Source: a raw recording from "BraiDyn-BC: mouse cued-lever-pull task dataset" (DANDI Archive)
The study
Water-restricted, head-fixed mice were trained over 15 sessions to pull a lever with the right forelimb within 1 s of a tone and hold it for water, while the dorsal cortex was imaged. Rest and sensory stimulation under anaesthesia were also recorded.

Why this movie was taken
One of many sessions collected to relate cortex-wide activity to movement and learning; not chosen for its content. Awake male VGluT1-Cre::Ai162 mouse VG1-GC#48, 194 days old, training day 15 of 15. Wide-field imaging through intact skull; GCaMP6s in excitatory neurons reports population calcium, not single cells. Olfactory bulbs top, visual cortex bottom, left hemisphere left. Left panel: blue-excited fluorescence, fixed contrast. Right panel: blue minus violet dF/F against each pixel's 25th percentile in this clip, -3.6% (black) to +28.0% (white); some blood-flow signal remains on vessels. 199 frames, 0-59.4 s, each averaging 9 raw frames (about 0.3 s), so brief events blur. Spatial scale not recorded. Tones (0.2 s): 3.8, 45.0 s (pull too short), 8.7, 25.5 s (successful), 32.3 s (missed). Water: 9.1, 25.9 s. Main pulling bouts: 4.3-5.0, 8.8-12.8, 16.4-17.3, 20.8-21.8, 25.5-28.5, 33.6-35.3, 40.2-41.2, 48.6-50.3 s, plus brief pulls.

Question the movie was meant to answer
Does cortical activity change around tones, pulls, licking, water or body movement, and if so where and when?

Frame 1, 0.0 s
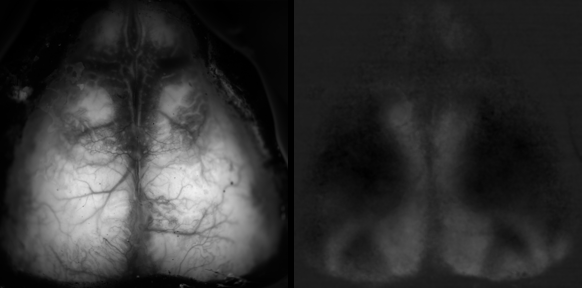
The dorsal cortex of this trained mouse is between main pulls, with modest activity concentrated along the midline. Its excitatory neurons carry GCaMP6s, which brightens as spiking lets calcium in. Each point therefore sums many cells and their processes, probably weighted toward the upper layers, and decays over some tenths of a second to about a second. Raw fluorescence shows the anatomy, with olfactory bulbs in front, frontal motor areas behind them, then somatosensory, retrosplenial and visual cortex, crossed by light-absorbing vessels; its brightness partly reflects expression and optics.

In the ratio signal, medial frontal cortex (probably secondary motor, M2), retrosplenial cortex and a rim around each visual area sit a few percent above their low reference level. The lateral sensorimotor cortex and the centre of each visual area are at or slightly below it. The near mirror symmetry suits callosally linked hemispheres sharing a brain-wide state. In other mice, a medial pattern like this often accompanies quiet wakefulness, but one frame cannot show whether it is rising or fading.

The task will test how sound, a right-forelimb pull and water alter this pattern. Crossed corticospinal output predicts a left motor bias for the pull, although in other studies movement and licking commonly engage both hemispheres broadly.

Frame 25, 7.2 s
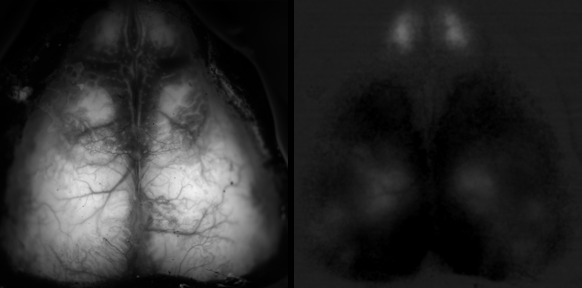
The dorsal cortex passes through two bilateral sensorimotor activations, one building from 0.6 s and peaking near 1.2-1.5 s, the other building from 5.1 s and peaking near 5.7 s. In each, frontal motor and lateral somatosensory cortex rise together with parasagittal patches, probably hindlimb and trunk areas, and most of the rise has gone within about 2 s. Both probably reflect movement, with motor output and sensory return combined. The sagittal sinus and its tributaries brighten at each onset, so a fast vascular or tissue change accompanies them.

The left parasagittal patch is the stronger in both (about 18% against 13%, then 16% against 12%). That fits right-forelimb use, but its medial position fits hindlimb or trunk support too. On the listed clock, activity is still weak and diffuse during the short pull (4.8 s), strongest in right visual cortex, where it was already rising by 3.9 s, and the second activation starts as that pull ends. Pulling, licking and body adjustment cannot be separated.

The olfactory bulbs brighten with both activations and outlast them, perhaps through sniffing-driven mitral and tufted cell activity. By 7.2 s, frontal and retrosplenial cortex sit below reference, from reduced firing or residual blood-volume signal.

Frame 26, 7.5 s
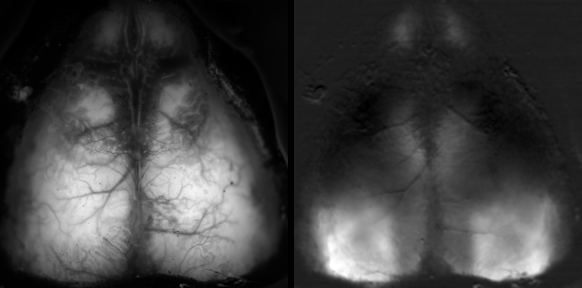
Visual cortex switches on abruptly in both hemispheres, while the parasagittal somatosensory patches fade and the olfactory bulbs dim. Within about 0.3 s, excitatory neurons of probably primary visual cortex and the surrounding higher visual areas go from near or below reference to around 20%. Activity is strongest along the posterolateral rims and weaker in the centres. Medial frontal and retrosplenial cortex rise too, by roughly 10%, whereas lateral frontal and sensorimotor cortex stay low.

No tone or main pull is listed at this moment, and the load sensor is nearly still (0.2), so neither task events nor a large body movement explains it. An eye movement, blink or change in light could drive both visual areas through the thalamus; in mice, saccades also bring non-visual pulvinar input to primary visual cortex (PMC9534749). An arousal shift could contribute, but none of these is shown here. Newly embossed vessels and skull edges indicate only a very slight tissue shift. Displacement could distort small details, but not easily produce broad, paired activation that stops sharply at the retrosplenial border. Blood flow is also too slow to be the main cause.

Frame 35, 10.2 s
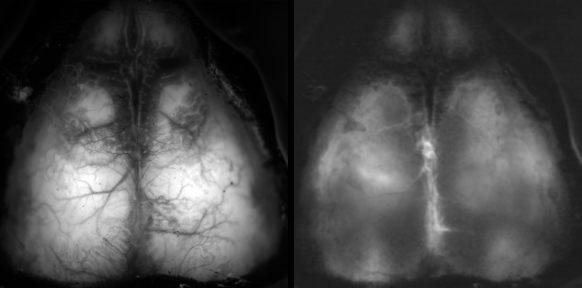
The dorsal cortex falls quiet after its visual burst, then enters a broad sensorimotor activation from about 9.6 s. The visual response collapses first, losing about 60% within 0.3 s and falling below reference by 8.4 s, so its drive was brief and probably gave way to suppression or residual blood-volume signal.

Only a faint frontal rise is present at 9.0 s. Frontal motor and lateral somatosensory cortex turn on in both hemispheres from 9.6 s, and by 10.2 s the olfactory bulbs and posterior visual cortex have joined. On the listed clock this follows tone (8.7 s), pull (8.8 s) and water (9.1 s) by half a second or more, but with about 0.3 s averaging and one trial no single trigger can be named. Pulling, licking and swallowing together would be enough. A left parasagittal patch, probably limb somatosensory cortex, is again the strongest (about 17% against 12% on the right), as in the two earlier activations and as right-forelimb use predicts.

The bright midline follows the sagittal sinus and its tributaries, and it brightened at the start of both earlier activations too, so it probably reflects a blood change or tissue movement rather than neurons.

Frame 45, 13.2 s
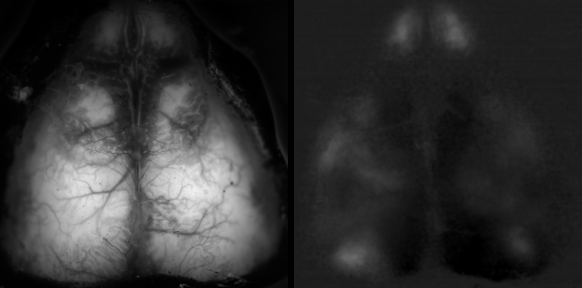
The dorsal cortex sustains its sensorimotor activation for about three seconds, then shuts down. The left parasagittal limb patch peaks at about 11.1-11.4 s (roughly 22% against 16% on the right) and stays brighter through 12.6 s, strengthening the contralateral bias. It may combine right-forelimb feedback with hindlimb or trunk bracing, since its medial position fits hindlimb cortex at least as well as forelimb. Bilateral activity around it probably includes licking and posture.

Sensorimotor activity declines gradually from about 12 s and steeply after 12.3 s, close to the listed end of the pull at 12.8 s. By 13.2 s, only faint lateral activity remains, with medial and retrosplenial cortex below reference. The olfactory bulbs climb until about 12.3 s and outlast the cortex, as after earlier activations, probably with continued sniffing. Small posterolateral visual patches emerge from 12.6 s, stronger on the left; their trigger is unknown.

The midline signal halves within 0.6 s and flickers back weakly. The vessels brighten without the paired dark edge that a shift would leave, so displacement alone is a poor explanation. In other mice the draining veins beside the sagittal sinus change blood content rapidly at movement onset (PMC11931294), but this movie does not establish the source.

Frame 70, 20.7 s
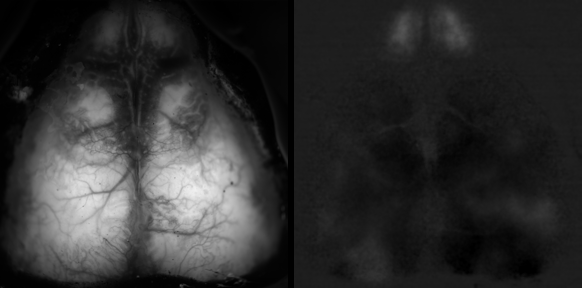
The mouse's visual cortex fires a strong brief burst at 16.2 s, followed by a broad sensorimotor activation from 18.0 s. In the burst, visual populations climb within about 0.3 s to roughly 27% on the right and 15% on the left, with smaller medial frontal and retrosplenial rises. By 16.8 s it has largely faded, leaving faint anterolateral activity. It resembles 7.5 s but is right-biased; an eye movement is possible, though the eyes are not recorded.

From 18.0 s, frontal motor and somatosensory cortex rise on both sides as midline vessels brighten. Frontal activity fades first, while both parasagittal patches remain strong at 19.5 s, perhaps reflecting limb and trunk feedback. The left patch leads until about 18.6 s and is nearly matched by 19.2 s. The olfactory bulbs again peak later and outlast the cortex, and at 20.7 s sensorimotor cortex is back at or below reference.

On the listed clock the mouse is nearly still at 18-20 s (load 0.2). Yet cortical onsets at 0.6, 5.1, 9.9 and 18.0 s are spaced like the pulls listed at 16.4, 20.8, 25.5 and 33.6 s, and the longest activation matches the longest of these pulls. The listed events therefore probably run about 15.7 s late for these frames, making this activation the late pull of the missed trial.

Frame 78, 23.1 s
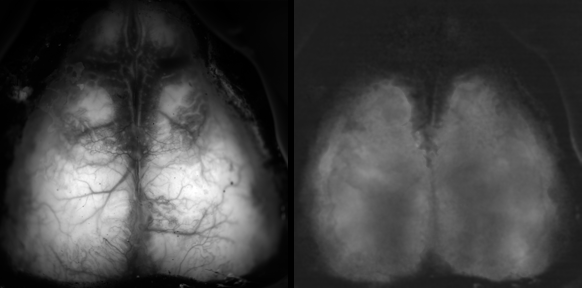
The whole dorsal cortex activates almost at once at 23.1 s. Within 0.3 s, excitatory populations from frontal to visual cortex rise together, by roughly 10%, without the strong area boundaries of earlier events. The olfactory bulbs and midline sinus stay dark, arguing against a uniform light change, and the rise is too fast for blood flow. If the listed events do run about 15.7 s late, a brief pull recorded at 38.9 s falls here, so a short movement is the likeliest cause. An interictal-like discharge, reported in some GCaMP6 lines, is another possibility. Such discharges were usually largest anterolaterally and were not seen in seven Slc17a7-Cre;Ai95 mice (PMC5604087), which share this mouse's driver gene but not its reporter; one frame cannot decide.

Before this, sensorimotor limb cortex stayed low, with only faint frontal patches on both sides. Visual cortex peaked at 21.6 s, much more strongly on the right (about 12% against 2%), then fell below reference by 22.2 s; its trigger is unknown, perhaps eye movement. Medial frontal and retrosplenial activity persisted. The 20.8-21.8 s pull listed for this quiet stretch more probably belongs to the activation that began at 5.1 s.

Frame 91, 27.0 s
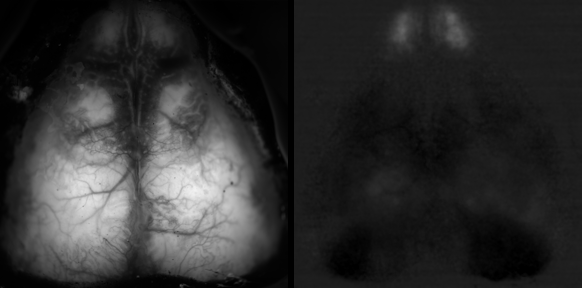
The mouse's sensorimotor cortex reaches its strongest activation so far, then returns to reference within about two seconds. Frontal motor and somatosensory populations rise from 24.6 s and are intensely active in both hemispheres at 24.9-25.2 s, while medial retrosplenial and much of right visual cortex stay lower. Activity is declining by 25.8 s and sits near or below reference by 27.0 s.

Taken literally, the listed clock would have the cortex active before the 25.5 s tone and silent for the end of a pull that lasts to 28.5 s. Moved about 15.7 s earlier, as the preceding activations suggest, the record instead places the 40.2-41.2 s pull, in the 2 s bin with the highest load reading of the clip, on this surge. Movement is therefore the simpler cause, and neither preparation before the tone nor a cortically silent hold is supported. The right limb region matches or exceeds the left, so the contralateral bias is not consistent.

The 23.1 s global event had mostly collapsed by 23.7 s, leaving left limb and lateral patches. The olfactory bulbs joined it late and weakly, rising a few percent from 23.4 s. After the larger surge they again outlast the cortex, while visual cortex ends below reference.

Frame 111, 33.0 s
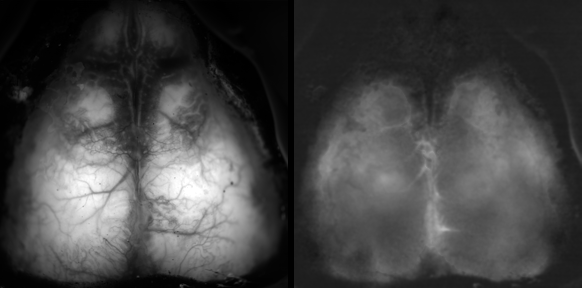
The mouse's cortex is entering a broad sensorimotor activation by 33.0 s, after a separate burst in right visual cortex. At 33.0 s, having begun to rise around 32.7 s, frontal motor and lateral somatosensory cortex are raised in both hemispheres, with a left limb patch and bright midline vessels. The listed clock puts this before a pull at 33.6 s, but moving the record about 15.7 s earlier sets the 48.6 s pull at about 32.9 s, so it more probably accompanies pull onset than preparation.

Around 32.1 s, right visual cortex saturates (about 27%, against 6% on the left) while both parasagittal limb regions dip slightly. The right bias, also seen at 16.2 and 21.6 s, suggests left-eye input, perhaps from gaze or a visual stimulus.

Earlier, cortex is mostly quiet at 29.1 s. Retrosplenial cortex rises first, to about 10% at 29.7 s, then the rest of the cortex joins at 30.0 s and subsides by 30.9 s. This resembles the 23.1 s event but is strongest in retrosplenial cortex. The moved record places a tone at about 29.3 s and a brief pull at about 30.0 s, so a cue followed by a short movement could produce this sequence, although one case cannot show it. The olfactory bulbs only recover from below reference to near it.

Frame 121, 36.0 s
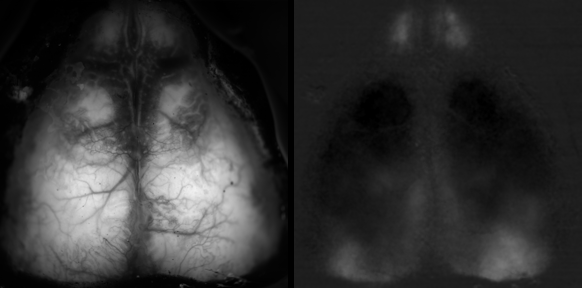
The mouse's sensorimotor cortex surges to a peak at 33.6 s, then shuts down by about 35.4 s. At the peak, frontal motor and somatosensory populations are intensely active on both sides, and the left limb patch is near the top of the range. It leads again at 33.9 s, as expected for right-forelimb use, but the sides nearly match by 34.5 s and the right is broader at 35.1 s. Any contralateral bias is therefore early and brief here, perhaps tied to pull initiation, with bilateral bracing or posture dominating later. With the listed record moved about 15.7 s earlier, this surge spans the pull listed at 48.6-50.3 s, now about 32.9-34.6 s, and fades soon after release. No water is listed for this pull or for the late pull the unmoved clock would place here, so water is not required for such activation.

Frontal cortex fades first, while a band behind the somatosensory cortex, probably parietal or higher visual, appears by 34.5 s and lingers, stronger on the right. By 36.0 s, frontal motor cortex is well below reference, from reduced firing or residual blood-volume signal; visual patches, again right-biased, and faint retrosplenial activity replace it. The olfactory bulbs, dark at 33.0 s, peak around 34.5-35.1 s and again outlast sensorimotor cortex.

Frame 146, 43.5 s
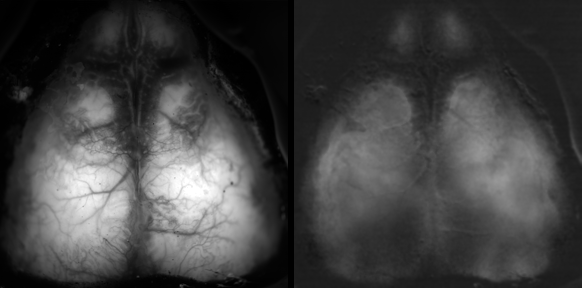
The mouse's cortex moves through several separate states, with brief broad activations at 37.2 and 40.2-40.5 s and a larger one starting at 43.5 s. At 37.2 s, frontal, lateral somatosensory and retrosplenial populations rise together by about 5-9%, with visual centres lower and the olfactory bulbs dark. At 40.2-40.5 s frontal and somatosensory cortex rise again by about 5-10%, slightly more on the right, and are nearly back at reference by 41.1 s. With the listed record moved about 15.7 s earlier, brief pulls fall at about 37.4, 40.4 and 43.5 s. Brief pulls giving brief, widespread rises favour movement over a discharge for these and the similar earlier events.

Visual activity takes two forms. At 38.4 s it is intense and right-biased (about 21% against 2%), with frontal cortex at or below reference. At 42.3 s it is nearly symmetric, rim-weighted and joined by medial frontal cortex, as at 7.5 s, but it too began on the right at 41.7 s. The two forms may therefore share a drive, such as an eye movement, that sometimes engages both sides.

By 43.5 s, broad sensorimotor activation, slightly stronger on the right, accompanies faint vessel edges; the bulbs brighten too.

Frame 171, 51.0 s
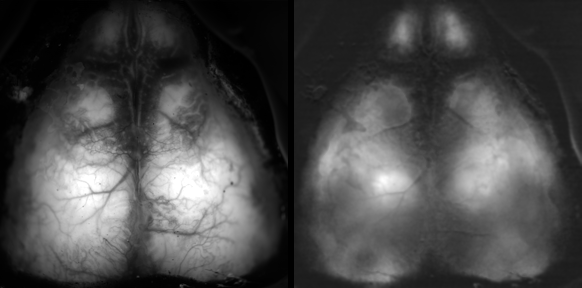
The mouse's limb cortex surges and subsides, visual cortex then dominates for several seconds, and a burst in both visual areas gives way to a new sensorimotor activation. At 44.1-44.7 s both parasagittal limb regions are near the top of the range (about 23-26%), evenly matched, and by 45.9 s most of this has gone.

Visual cortex is active almost alone at 46.2-47.4 s, left-biased at 48.6 s, and then jumps at 49.2-49.5 s to about 20-25% on both sides, its strongest joint activation so far. Medial frontal and retrosplenial cortex rise with it by about 10%, while limb cortex stays at reference. A very slight tissue shift accompanies it, as at 7.5 s; eye movement or a visual change remains a guess. Its lateralisation is clearly not fixed.

Sensorimotor cortex starts to rise at 50.1 s and by 51.0 s both limb regions are strongly active, led by the left. The olfactory bulbs brighten by 49.5-49.8 s, so they do not simply trail it; sniffing may start independently.

The listed 45.0 s tone and 48.6-50.3 s pull should not be read against these frames. Moved about 15.7 s earlier, the supplied record ends near 44 s, so the resting limb signal at 48.6-49.8 s is not evidence of a silent pull.

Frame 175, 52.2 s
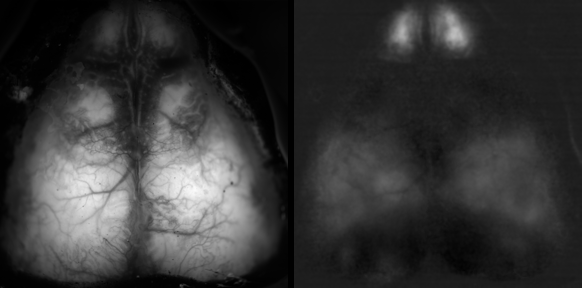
The mouse's sensorimotor cortex holds its activation for about half a second, then shuts down from front to back, with no correctly timed behavioural record to explain it. The left limb patch stays near its peak through 51.3 s and is still the strongest at 51.6 s. By 51.9 s frontal motor cortex has mostly faded, while both limb regions, now matched, remain active alongside a posterolateral band of similar strength on the two sides. The order resembles the 33.6 s event and would fit motor drive ending before limb and trunk feedback, although different decay rates could also produce it.

By 52.2 s only faint bilateral somatosensory activity remains. Retrosplenial and medial visual cortex have dropped below reference; they were the less active regions, so reduced firing seems likelier than local blood-volume aftereffect, which still cannot be excluded. The olfactory bulbs strengthen to about 51.9 s and stay bright as the cortex quiets, supporting a separate drive such as continued sniffing.

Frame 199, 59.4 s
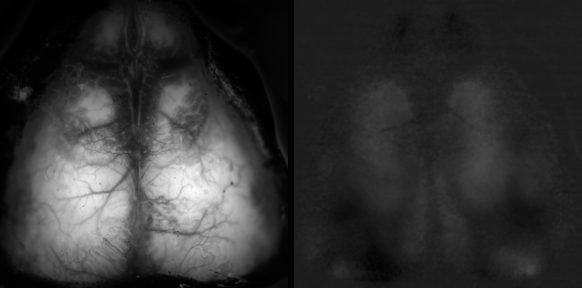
The mouse's cortex goes through one more visual burst and broad activation, then settles into a weak medial pattern. At 53.4 s, medial somatosensory and retrosplenial cortex are below reference. At 54.0 s right visual cortex jumps to about 24%, against 8% on the left, while limb cortex is still dark. By 54.3 s frontal and lateral somatosensory populations have risen to 7-9% ahead of the parasagittal limb regions, and by 54.6 s activity spans frontal to visual cortex, with bright midline vessels as in earlier activations. At 55.8 s frontal activity has faded, leaving both parasagittal limb regions strong, the right slightly more so, and the olfactory bulbs near their peak. Movement followed by limb or trunk feedback fits this order, though nothing in the aligned record covers it.

Medial cortex is again below reference at 57.0 s, and right visual cortex rises slightly at 58.2 s. By 59.4 s, faint frontal, parasagittal and retrosplenial activity with dark bulbs partly recalls the opening state, probably quiet wakefulness. With the listed events moved about 15.7 s earlier, all eleven pulls listed from 16.4 s onward fall at the start of a cortical rise, so activation in this clip tracks pulling and the body movement around it better than tones or water.

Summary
The mouse's dorsal cortex is a set of linked excitatory populations whose calcium rises with spiking. Thalamic, callosal and neuromodulatory inputs, known from other work, probably let it switch quickly between states. It began with weak medial activity (0.0 s), then alternated among three main patterns.

Bilateral frontal motor and somatosensory activation recurred, starting near 0.6, 5.1, 9.6, 18.0, 24.6, 33.0, 43.5, 50.4 and 54.3 s. Frontal activity often faded before the parasagittal limb regions, as if motor drive ended before body feedback. Visual cortex activated separately in bursts, near-symmetric at 7.5, 42.3 and 49.2 s, right-biased at 16.2, 21.6, 32.1, 38.4 and 54.0 s, left-biased at 48.6 s. Briefer, weaker rises spanned much of the cortex at 23.1, 30.0, 37.2 and 40.2 s, subsiding within about a second.

The olfactory bulbs lagged the cortex by about 0.6 s and usually outlasted it. By 59.4 s weak frontal, parasagittal and retrosplenial activity remained, with dark bulbs.

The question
Yes for pulls and body movement, but only if the event clock is corrected. As listed, load sensor and sensorimotor cortex are unrelated (correlation near 0), whereas in five other recordings, two from this mouse, they correlate at about 0.6-0.9. Moved about 15.7 s earlier, all eleven pulls listed from 16.4 s on fall at the start of a cortical rise, within about 0.2 s, and the load correlation reaches about 0.9. An offset in the supplied times is much likelier than coincidence, but the cause is unknown.

On that corrected clock, long pulls accompany strong bilateral sensorimotor activation (9.6-12.6, 18.0-19.5, 33.0-34.8 s) and brief pulls mostly brief rises. The left limb lead expected for the right forelimb appears in several activations (22% against 16% at 11.1 s) but not all. Activation near the one covered water drop had already begun, and occurs without water elsewhere. Licks overlap pulls, so cannot be separated. Three covered tones gave no consistent response. Events after about 44 s have no aligned record.

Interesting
1. Brief pulls coincided, on the corrected clock, with near-global rises of 5-12% (23.1, 30.0, 37.2, 40.2 s). Movement or arousal is the likeliest cause; interictal-like discharges, seen in some GCaMP6 lines (PMC5604087), are less likely but not excluded. Check synchronisation pulses first, then raw-rate frames with video, pupil and electrocorticography.

2. Visual bursts often preceded the next sensorimotor rise by 0.3-2.4 s (16.2 before 18.0, 32.1 before 33.0, 49.2 before 50.4 s). Gaze shifts before acting, or a visual change, could explain this. The bursts are clear; the lead is exploratory. Track both eyes and the screen or room light, and repeat in darkness.

3. The bulbs usually outlasted sensorimotor cortex (12.3-13.2, 27.0, 51.9-52.2 s) but brightened slightly before it at 49.5-49.8 s, suggesting a separate drive such as sniffing. The timing is fairly secure, the source a guess; residual blood flow could contribute. Record respiration, then block the nostrils or image a calcium-insensitive fluorophore.

